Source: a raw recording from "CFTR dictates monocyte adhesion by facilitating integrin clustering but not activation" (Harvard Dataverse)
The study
The authors ask how CFTR, the channel mutated in cystic fibrosis, affects monocyte adhesion and the integrins that mediate it. This collection holds flow-chamber recordings from three days, with or without the chemokine CCL2 and with 0, 10 or 50 µM CFTR inhibitor.

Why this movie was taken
It is one of several fields of the condition without CCL2 (inferred from the folder label) and with 10 µM CFTR inhibitor (compound and timing not recorded). 'Rolling' names the assay, not what each cell does. The cells are monocytes, source not recorded for this assay; the paper describes a chamber coated with P-selectin and ICAM-1. Greyscale is transmitted light with DIC-like relief, with no fluorescent marker, so integrins cannot be seen. The dark band at the bottom appears to be the channel wall. Flow runs right to left (inferred); shear stress and time since flow began are unknown. Single panel, about 0.97 µm per pixel (inferred), about 500 µm across. Every third raw frame is shown: 200 frames, 0.3 s apart, 0 to 59.7 s, without registration or shading correction. Faster motion between frames may be missed. Cell density differs between fields.

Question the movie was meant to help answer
How do monocytes without added CCL2 behave on the coated surface under flow when CFTR is inhibited?

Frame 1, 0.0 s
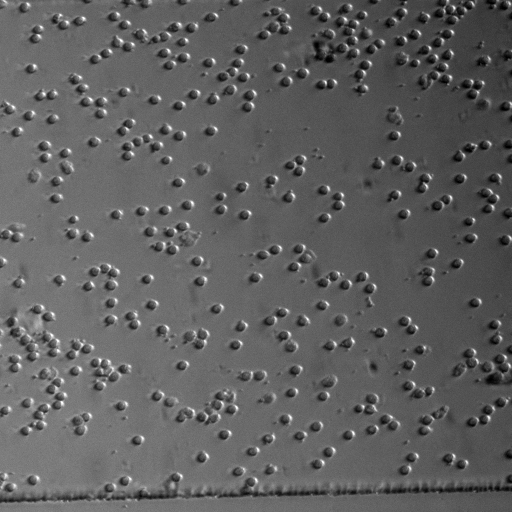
Monocytes lie scattered over a surface that mimics inflamed endothelium, with P-selectin to catch them and ICAM-1 to hold them. In work on leukocytes generally, PSGL-1 on microvilli forms short-lived bonds with P-selectin. As flow pulls these bonds apart at the rear and new ones form ahead, the cell rolls. Firm arrest needs β2 integrins such as LFA-1 to shift to a high-affinity state and grip ICAM-1, a switch that CCL2 can trigger through CCR2. Here no CCL2 was added and CFTR is inhibited, so the movie probes whether cells keep rolling, detach or arrest without that chemokine signal.

Several hundred cells are already on or near the surface, so much of the capture probably came before filming. Most are compact and round, roughly 9 µm across, with no obvious spreading, which fits either selectin-tethered cells or cells newly held by integrins. A few are flatter, granular and irregular; they may be spreading monocytes, or damaged cells or another cell type. Many cells sit in pairs, short chains and clusters, perhaps because bound cells catch passing ones or slow the local flow, though clumping before entry is also possible. One still frame cannot separate rolling from arrest; displacement will.

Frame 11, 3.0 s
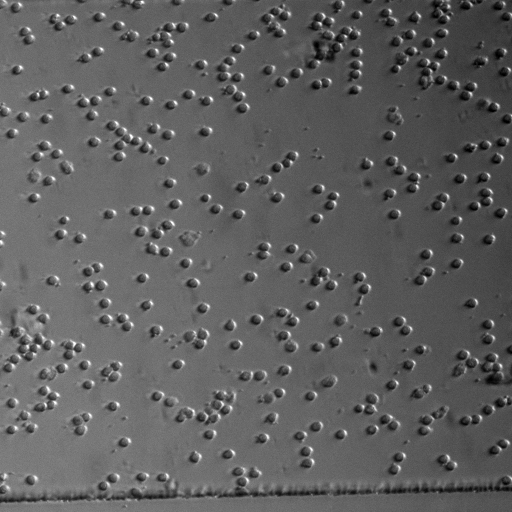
Most of the monocytes are rolling: P-selectin bonds hold them close to the surface but do not stop them. Many compact, round cells creep in the inferred flow direction, typically 5 to 14 µm in 3 s, or roughly 1.5 to 5 µm/s (median about 2.6). This is probably far slower than an unattached cell would drift, though shear is unknown. The advance is spread across the interval, as expected if bonds break at the rear while new ones form ahead.

Speeds differ even between neighbours, perhaps because bond numbers differ. Loose groups therefore rearrange: a trio near the field centre stretches into a line, so at least some groups are not stable aggregates.

A minority, about a quarter, stay put, including isolated round cells and the flat granular cells. Integrin grip on ICAM-1 could hold them even without CCL2, but so could a pause on long-lived selectin bonds; three seconds cannot tell. Without an uninhibited comparison, none of this can be assigned to CFTR.

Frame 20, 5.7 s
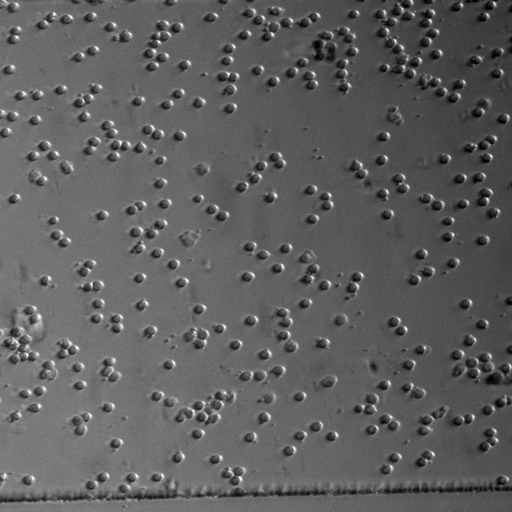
The monocytes are still mostly rolling, and most do so without large jumps, but in a minority a single cell alternates between being held and being released. An isolated cell left of centre advances about 25 µm in 2.7 s, much of it in a burst of roughly 10 µm within 0.6 s, with slower creep on either side. Fewer than one roller in ten makes such a jump in this interval. It fits rolling on few P-selectin bonds, where losing one frees the cell until another forms; the smoother rollers probably keep several bonds at once.

Near the centre, the upper cell of a touching pair rolls about 14 µm while its partner does not move. These two were neighbours, not firmly joined. Cells also roll up behind a stationary monocyte, so held cells can gather rolling ones into lines.

Attachment can also fail. In the column of cells above centre, a rolling monocyte reaches a stationary cell, blurs, and is gone by 4.8 s, probably lifted out of focus and carried away.

The flat granular cells and some round cells stay fixed, which lengthens their hold without proving integrin arrest.

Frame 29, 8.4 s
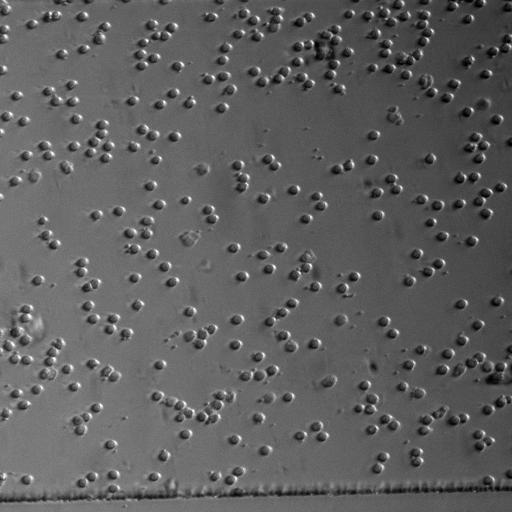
The monocytes continue to roll, most advancing about 5–12 µm in 2.7 s, while a fixed subset holds firm against the same flow. In the loose cluster below centre, one cell rolls about 18 µm past its neighbours, while many of those neighbours, several of them round, barely move. Round shape therefore does not reveal whether a cell is rolling or held. Many of the fixed cells lie in the lower half of the field, where other cells still roll past, so slower flow alone is unlikely to explain their hold. Stronger local bonds or partial integrin activation without CCL2 are possible.

Rolling also reshapes groups. Left of centre, two cells move toward a stationary one: one rolls about 11 µm and ends beside it, while the other covers about 22 µm, so the former diagonal becomes a short column.

Bonds sometimes fail: one cell of a touching pair left of centre is gone by 6.6 s, while the other keeps rolling, suggesting rapid detachment. CFTR's contribution remains unresolved.

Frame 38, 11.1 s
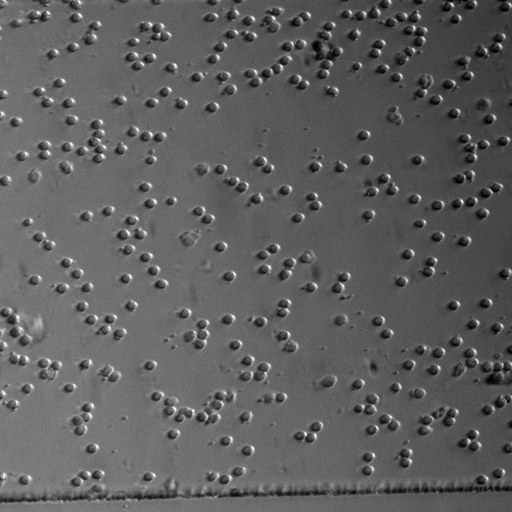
The monocytes are mainly still rolling, and several groups come apart because each cell's grip on the surface is set separately. Left of centre, a roller touching a held monocyte squeezes past it and slips roughly 20 µm within the first 0.6 s. It then creeps on about 12 µm over the next 2 s, slowing as it goes, while the held cell keeps its place. The roller probably lost most of its P-selectin tethers as it passed the obstacle and formed new ones just downstream. The held cell withstands the contact, so its own bonds are stronger or more numerous, whether tight selectin binding or an integrin grip on ICAM-1.

In a column of three near the centre, the lowest cell hardly moves while the others roll about 10 and 17 µm, turning it into a diagonal. Elsewhere, rolling cells settle against stationary ones, so held monocytes still collect neighbours.

Detachment continues at low frequency: a round cell near the channel wall has disappeared, probably released. Most of the previously fixed cells remain fixed, with no field-wide shift from rolling to arrest.

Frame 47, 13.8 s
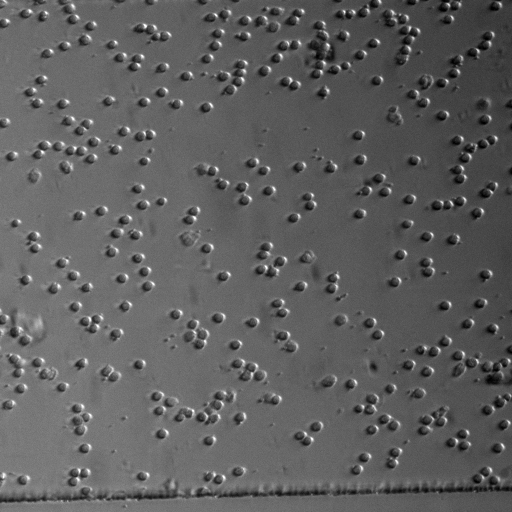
The monocytes keep rolling, and this interval shows how groups form and break around held cells while the rollers hardly change pace. Left of and above centre, three rolling cells advance roughly 10–25 µm and by about 12.6 s are stacked just upstream of a stationary monocyte. They do not stop there: over the next 1.2 s they creep on together by about 4–8 µm, an ordinary rolling speed. Their grouping therefore needs no shared hold; at this point they are simply rolling side by side.

A column of five farther downstream has a different make-up. Its middle cell never moves, while the four around it creep by about 3–9 µm until 13.2 s, at or near the usual rolling pace. Two of the four then slip about 10–15 µm within 0.6 s, the top one rolls on by about 4 µm and the lowest by 1–2 µm. The column was a held cell with rollers passing it, and their tethers failed one by one.

Below centre, two cells of a group of four stay fixed as the other two roll past, so a persistent held subset remains. Its bonds, and CFTR's role, remain unresolved.

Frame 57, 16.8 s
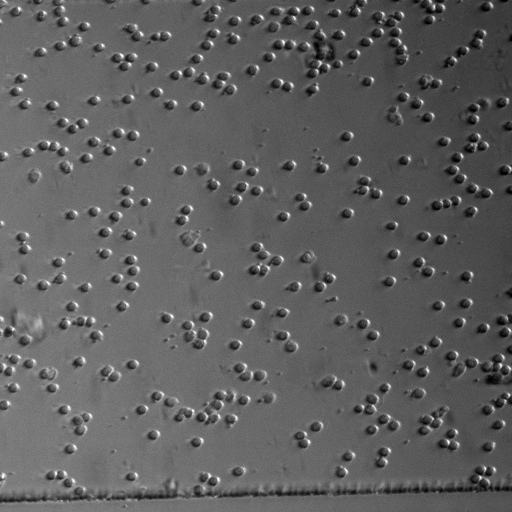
The monocytes go on rolling, most by 5–15 µm, but contacts now both delay and free them. Left of centre, a round cell sits just upstream of a flat granular cell for over 2 s, then within 0.6 s is about 30 µm farther on, past the obstacle. That jump is far faster than its neighbours' creep, so the cell probably lost most of its P-selectin tethers while squeezing around, then slipped almost freely.

Higher up, a trailing monocyte swings around its touching neighbour and is gone by 16.2 s. Perhaps contact pushed it away from the coating, leaving too few bonds to resist flow.

The rollers that had stacked beside a stationary cell partly peel away into a downstream string, while that cell stays put. Their slowing was therefore a temporary hold, not arrest. The fixed subset remains the better candidate for integrin grip, although tight selectin binding is still possible and CFTR's role is untested here.

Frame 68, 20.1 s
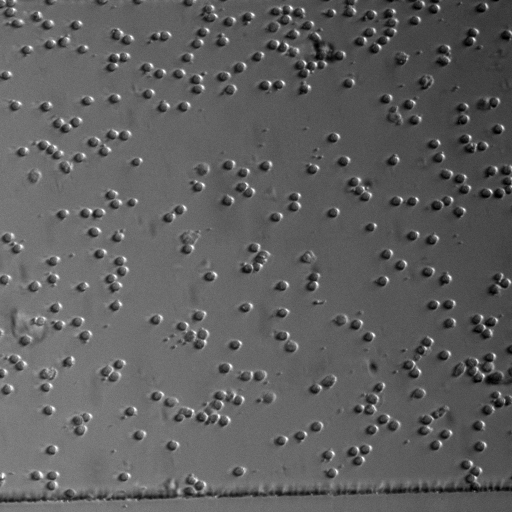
The monocytes are still rolling, typically 5–15 µm over this interval, and one release shows how quickly a loosened cell can be caught again. Upstream and right of centre, three cells in a touching row hold until about 17.4 s. Within 0.6 s one of them is 20–30 µm farther on, behind another roller, and then creeps only about 3 µm in the next 2 s. Most of its tethers probably failed together, then new P-selectin bonds formed before it left the surface.

Recapture is not assured: the isolated round cell just downstream of a flat granular cell, left of centre, rolls slowly and then vanishes around 19.5 s, probably detached.

Held and mobile cells remain intermixed. Below centre, one monocyte rolls roughly 22 µm away from a partner that does not move. That partner and several lower clusters have stayed fixed throughout the interval, while rollers entering from upstream replace departing cells. Nothing suggests a general move toward arrest.

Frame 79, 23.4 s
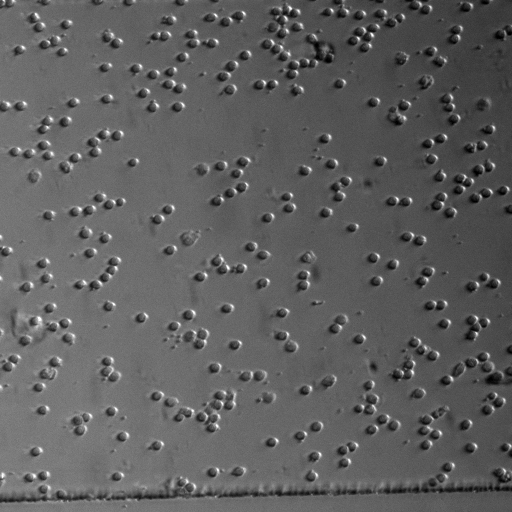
Most monocytes keep rolling, by about 5–20 µm, and this interval shows what a held cell does to a roller that meets it: it delays the roller more often than it captures it. Right of centre, a trailing monocyte advances about 10 µm in 0.6 s onto a fixed cell, barely moves for about 1.5 s, then rolls on to lie beside it. Farther down, another waits against a stationary, paler cell until 22.2 s, then covers about 11 µm in 0.6 s around it. The obstacles do not shift, so their own bonds withstand the contact, while each roller's hold was partly mechanical and broke free.

Clusters stay loose too. At the centre, two lower members slip about 15 µm each between 21.0 and 21.6 s and end roughly 35–40 µm downstream, while a third creeps only about 6 µm and the top cell hardly moves. The pair may have been loosened by pushing against each other, but the others' tethers held. The monocyte below the large granular cell also leaves it.

Several round cells below centre remain exactly in place while others roll past. Integrin grip or durable P-selectin binding could explain this; CFTR's role is still unresolved.

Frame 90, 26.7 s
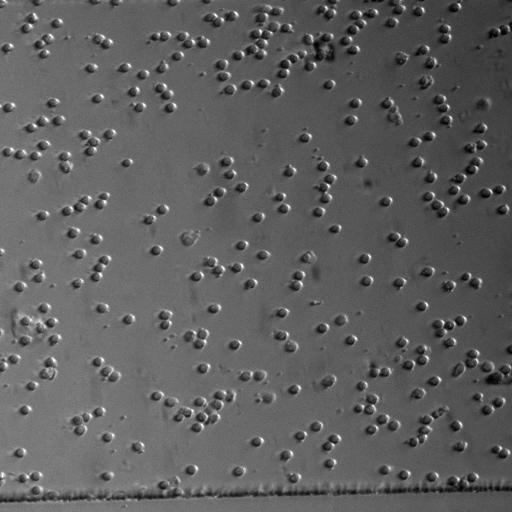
The monocytes are still mostly rolling, but this interval shows how fragile that hold is. Right of centre, three are lost between 26.1 and 26.7 s: the trailing cells of two pairs and the middle cell of a loose trio. Their neighbours creep on without a surge, so a strong flow pulse is unlikely. More probably each lost its last P-selectin tethers; in the pairs, contact with the leader may have pushed the follower off the coating, and one blurs before vanishing, as if lifting. Another trailing cell also blurs but ends against its leader, apparently recaptured.

Crowding also stalls rollers: farther upstream, a cluster jumps about 17 µm in 0.6 s toward a slower cell, then creeps only about 5 µm in 2 s.

Durable bonds persist beside weak ones. Two rollers leave fixed partners, advancing about 22 and 13 µm, and several cells below centre remain in place. Whether integrins hold them, and whether CFTR inhibition matters, is still open.

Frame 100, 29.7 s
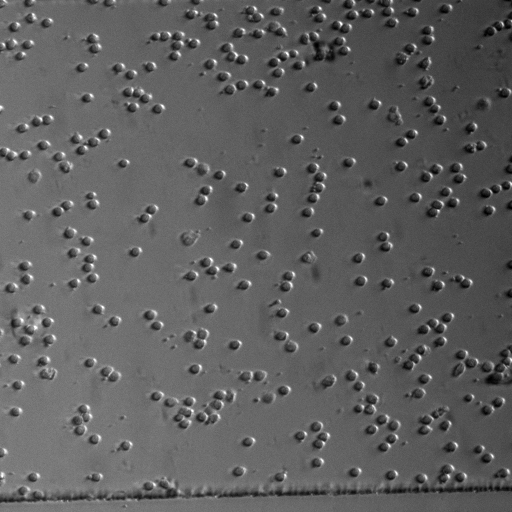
Most monocytes keep rolling, by about 5–20 µm, and contact now redirects cells without stopping them. Left of centre, a roller creeps until 27.6 s, then moves roughly 20 µm in 0.6 s onto a paler fixed cell, and by 28.8 s lies just downstream. The pale cell does not shift, so flow overcame the roller's tethers, and new P-selectin bonds probably caught it beyond the obstacle.

Right of centre, a touching pair turns from a diagonal into a column over about 1.5 s, as the trailing cell swings alongside its slower leader; both then creep on together. Their bonds to the surface evidently let them pivot, though weak cell–cell adhesion could keep them touching.

Two round cells nearer the channel wall are gone by 29.7 s, probably detached. In the large lower cluster, two members roll about 10–12 µm while most stay fixed, so durable and breakable holds still coexist, with no drift toward general arrest.

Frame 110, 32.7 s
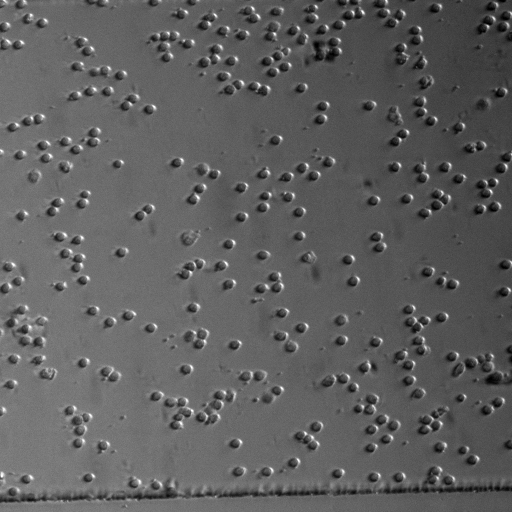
Most monocytes are still rolling, by about 5–20 µm, and a touching column near the centre shows that each cell lets go on its own schedule. One middle member slips about 10 µm by 30.3 s and then creeps. The cell above it apparently jumps about 22 µm between 30.6 and 31.2 s, then adds only about 3 µm in 1.5 s. The other three advance just 6–10 µm. Separate tether failures, each followed by recapture on P-selectin, probably explain this better than a flow pulse.

Right of centre, two isolated rollers fail to hold: one is gone by 31.2 s, the other by 32.1 s, both probably detached. Just beside the first, a round monocyte has not moved at all.

Near the channel wall at left, three cells of a cluster also stay fixed while the two at its edges roll about 14 µm downstream. Strong and weak holds thus persist micrometres apart, pointing to cell-specific bonds, whether integrin or durable selectin.

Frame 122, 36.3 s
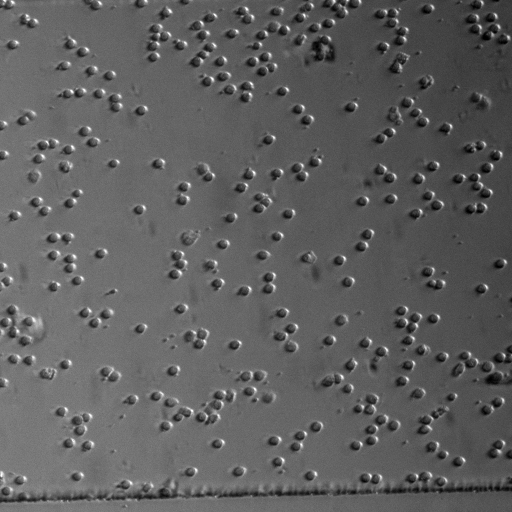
Most monocytes keep rolling, by about 5–20 µm, and two exchanges show that slow cells gather rollers and lose them again. Right of centre, one member of a touching pair slips about 11 µm by 33.3 s, creeps on, and by 35.7 s lies beside a different roller downstream. Its former partner advances only about 4 µm. Near the centre, a roller creeps until 35.1 s, jumps about 11 µm in 0.6 s onto a slow pair, then nearly stops, its tethers probably now helped by contact.

Left of centre, the leading cell of a touching pair is gone by 33.3 s, while the follower creeps on. Pushing off the coating is therefore not peculiar to followers; the leader's own bonds may simply have failed.

Isolated round cells near the centre and a tight trio below it remain fixed as others roll by, so a durable hold does not require neighbours. It could be integrin or long-lived selectin binding.

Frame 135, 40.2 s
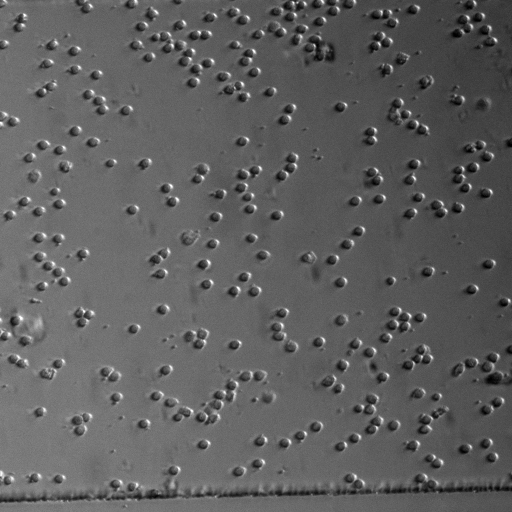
Most monocytes keep rolling, by about 5–20 µm, and a few long slips show how briefly a cell stays loose before the surface catches it again. Near the centre, one member of a touching trio apparently slips about 35 µm between 36.9 and 38.4 s, then creeps only about 7 µm in 1.8 s, while its two neighbours advance roughly 13 µm. Probably most of its P-selectin tethers failed before new ones slowed it. An isolated roller just above slips about 11 µm in 0.6 s and then creeps too, so contact is not needed for such a release.

Left of centre, the middle cell of a column overtakes both partners, again showing separate grips. A roller pivots around a pale fixed cell and stays touching it.

Near the channel wall, the two edge rollers of the lower-left cluster are gone by 40.2 s, probably detached, but its three fixed cells remain, as does the tight trio below centre. Their hold has outlasted many neighbours' slips, which favours integrin grip without proving it.

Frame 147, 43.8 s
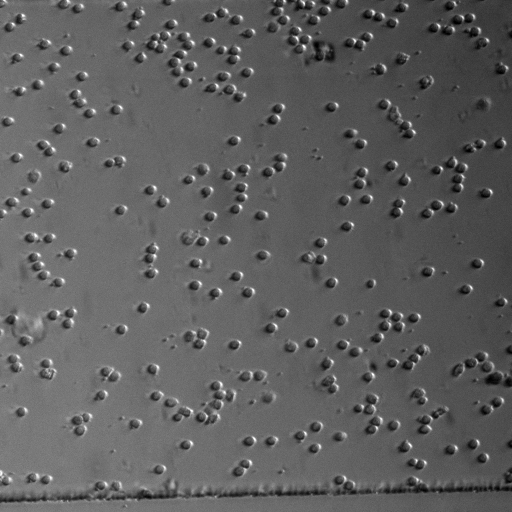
Most monocytes keep rolling, typically by 5–20 µm, and a single roller can change pace with nothing beside it. Left of centre, an isolated cell advances about 25 µm onto a small cell that barely moves. It creeps at first, covers about 8 µm in 0.6 s around 42 s, nearly halts, then speeds up again. With no neighbour to push or shield it, this stepping probably reflects its own small and changing number of P-selectin bonds.

Slow cells again gather rollers and give them up. Right of centre, one monocyte rolls about 11 µm onto a fixed cell and another covers about 25 µm to stack beside the first. The roller that had stayed beside a pale fixed cell now leaves it by about 9 µm, so that contact was only a delay. A touching trio at lower left also opens, its leader advancing about 26 µm.

A long hold can also fail. In a short column below centre, one member that had kept its place to within a few micrometres since filming began creeps from about 41 s and is gone by 43.8 s, probably detached; the upstream cell has not moved. Duration alone is therefore not proof of an integrin grip. Both fixed trios stay in place, and CFTR's role stays untested.

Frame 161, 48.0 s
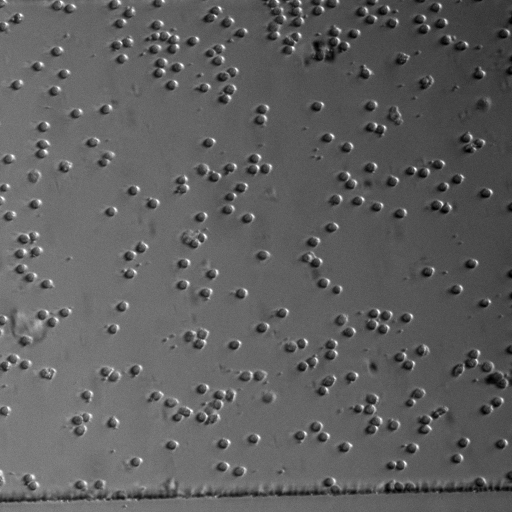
Most monocytes keep rolling, by about 5–25 µm, and one touching column shows separate grips giving way in sequence. Left of centre, its lowest cell moves about 12 µm between 44.1 and 45.3 s, while its middle cell covers a similar distance only between 45.6 and 47.4 s. The top cell just creeps about 10 µm over the whole interval. Staggered advances argue for local P-selectin tether loss, not a flow pulse.

Slips end in different ways. Nearby, a roller jumps about 20 µm in 0.6 s, soon meets a slower cell and creeps on beside it. Higher up, one cell of a touching pair slips about 15 µm by 44.4 s, then repeatedly blurs as it travels and is gone by 48.0 s, probably failing to re-form enough bonds.

Another monocyte rolls smoothly, about 22 µm at close to 5 µm/s without a pause or jump, and joins a cell already touching the large granular cell. Such continuous rolling fits several overlapping P-selectin bonds, so losing one does not release the cell. Both fixed trios and several isolated round cells stay put, so their hold is durable, perhaps through integrins.

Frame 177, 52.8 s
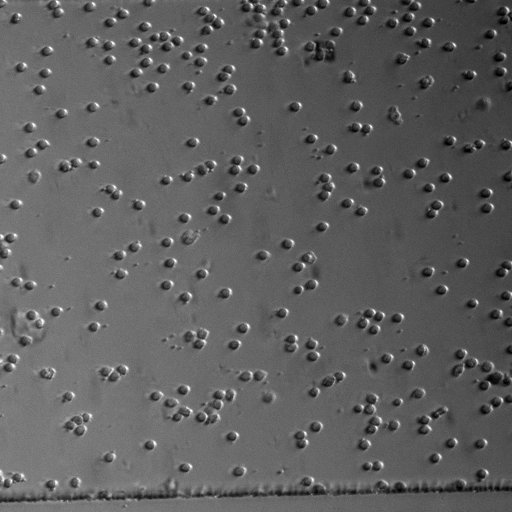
Most monocytes keep rolling, by about 9–24 µm, and one long slip shows that blurring need not mean loss. Left of centre, the lower cell of a touching pair blurs by 48.9 s and is apparently caught by 49.5 s about 50 µm downstream, behind another roller. Its former partner only creeps. The slipping cell probably lost most of its tethers yet stayed close enough to the coating to rebind P-selectin.

The large granular cell sheds both attached monocytes: one slips about 14 µm by 48.9 s, then creeps, while the other is no longer seen there, probably detached. Beside a pale fixed cell near the centre, one roller squeezes past as the next arrives, so contact there remains a delay. An isolated cell near the channel wall is gone by 51.9 s.

A held cell also lets go. Right of centre, an isolated monocyte that had not moved since filming began edges forward from about 50 s, then slips about 10 µm between 51.9 and 52.8 s. A hold of fifty seconds can therefore still break, as a few remaining bonds would allow. The two fixed trios and several isolated round cells have not shifted; integrin grip without CCL2 remains possible for them, but CFTR's role cannot be read here.

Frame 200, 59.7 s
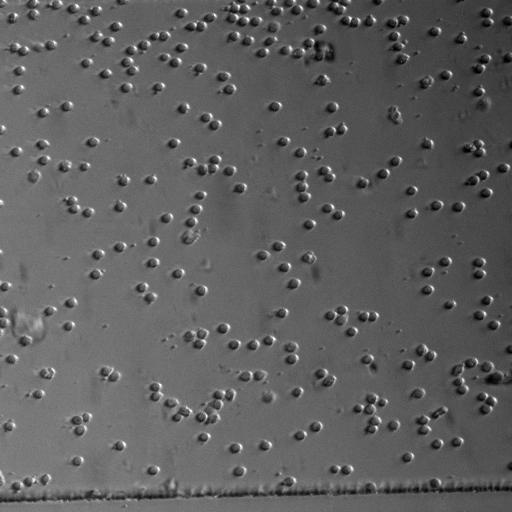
Most monocytes end the minute still rolling, typically 15–30 µm over this interval, with no move toward general arrest. Left of centre, a follower reaches the roller ahead by 55.2 s and creeps in contact with it. Between 56.7 and 57.9 s it swings around that cell and moves about 30 µm, then slows, while the cell it passed keeps creeping at less than 3 µm/s. The overtaken cell is not dragged along, so contact did not couple them; the follower probably lost most of its tethers as it was pushed aside and rebound P-selectin beyond.

Beside a fixed cell near the centre, one monocyte rolls steadily past as a looser trio arrives, slowing slightly. Higher up, one cell of a touching pair rolls about 27 µm away while its partner does not move. Right of centre, an isolated monocyte newly released from a long hold is gone by 53.7 s, probably detached.

The tight trio below centre and the three held cells near the channel wall also stay put. Such durable holding without added CCL2 fits integrin–ICAM-1 bonds, but strong selectin binding remains possible. Whether CFTR inhibition alters this mix needs matched uninhibited fields.

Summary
Monocytes on this P-selectin and ICAM-1 surface were caught but mostly not stopped. Selectin bonds probably broke and re-formed under flow, so most cells rolled, typically at about 2–5 µm/s (median about 3), from the first seconds to 59.7 s. The field-wide pace stayed steady, with no flow pulse. Most rolling was nearly continuous; about once per cell per minute a roller slipped 10–30 µm, occasionally more, within about 0.6 s before creeping again (17.4 s, 27.6 s, 48.9 s). Some disappeared, probably detached (4.2 s, 26.1–26.7 s, 31–32 s), and rollers from upstream only partly replaced them: rolling cells fell from about 235 to 155. Groups were loose: touching cells separated, and fixed cells usually only delayed rollers (20–24 s, 48–53 s). A minority held firm. About 60 cells, including the tight trio below centre, the trio near the channel wall and several isolated round cells, kept their places for the whole minute. A few holds broke late: one of these cells left by 43.8 s after about 40 s, another slipped at about 52 s. Integrin grip on ICAM-1 could hold the rest, though durable selectin binding remains possible. No general shift to arrest occurred; the held share rose from 25 to 30% only because rollers left.

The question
With CFTR inhibited and no CCL2 added, most monocytes roll, some detach, and about a quarter stay fixed. The movie answers this descriptive question clearly for one field. It only partly answers how cells are held, because integrins are unlabelled; in neutrophils, P-selectin alone can extend β2 integrins near the bond within a second (PMC9692129), so holding without CCL2 need not be purely selectin. Companion fields from the same day give a first comparison over about 10 s. About 15–32% of cells were held in two uninhibited fields, 20–34% in this field and another at 10 µM, and over 70% in a field with CCL2 plus 10 µM inhibitor. So 10 µM without CCL2 looks much like no inhibitor, and the assay can register arrest. One sparser 50 µM field had about 60% held. Single fields at unknown shear cannot settle CFTR's effect. In other work, CFTR-deficient monocytes had an adhesion defect from poor integrin clustering with normal activation (PMC13685610), a step these images cannot show.

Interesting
1. Durably held cells were already in place at 0.0 s and stayed round; I could follow no roller into a lasting arrest, while at least three held cells began to move. Holding may be decided early, or by a pre-activated subset. I am moderately sure. Filming from the start of flow with LFA-1-blocking antibody, and imaging both integrin activation and clustering, would test it.

2. Held cells are commoner in the lower half, mainly in a band about 60–130 µm from the channel wall. Slower flow there is an unlikely cause: rollers in that band move at the usual pace, and those nearest the wall are the fastest, at about 4.4 µm/s. Denser coating or older deposits could explain it. I am fairly sure of the pattern but not the cause. Labelled coating and tracer beads would separate these.

3. Loosened cells often slip and are quickly caught again, even without neighbours (4.8–5.4 s, 37.2–37.8 s). Few tethers failing together, then rebinding, could explain it. I am fairly sure of the slips, less of the mechanism. Faster imaging at several P-selectin densities should change slip length and frequency.

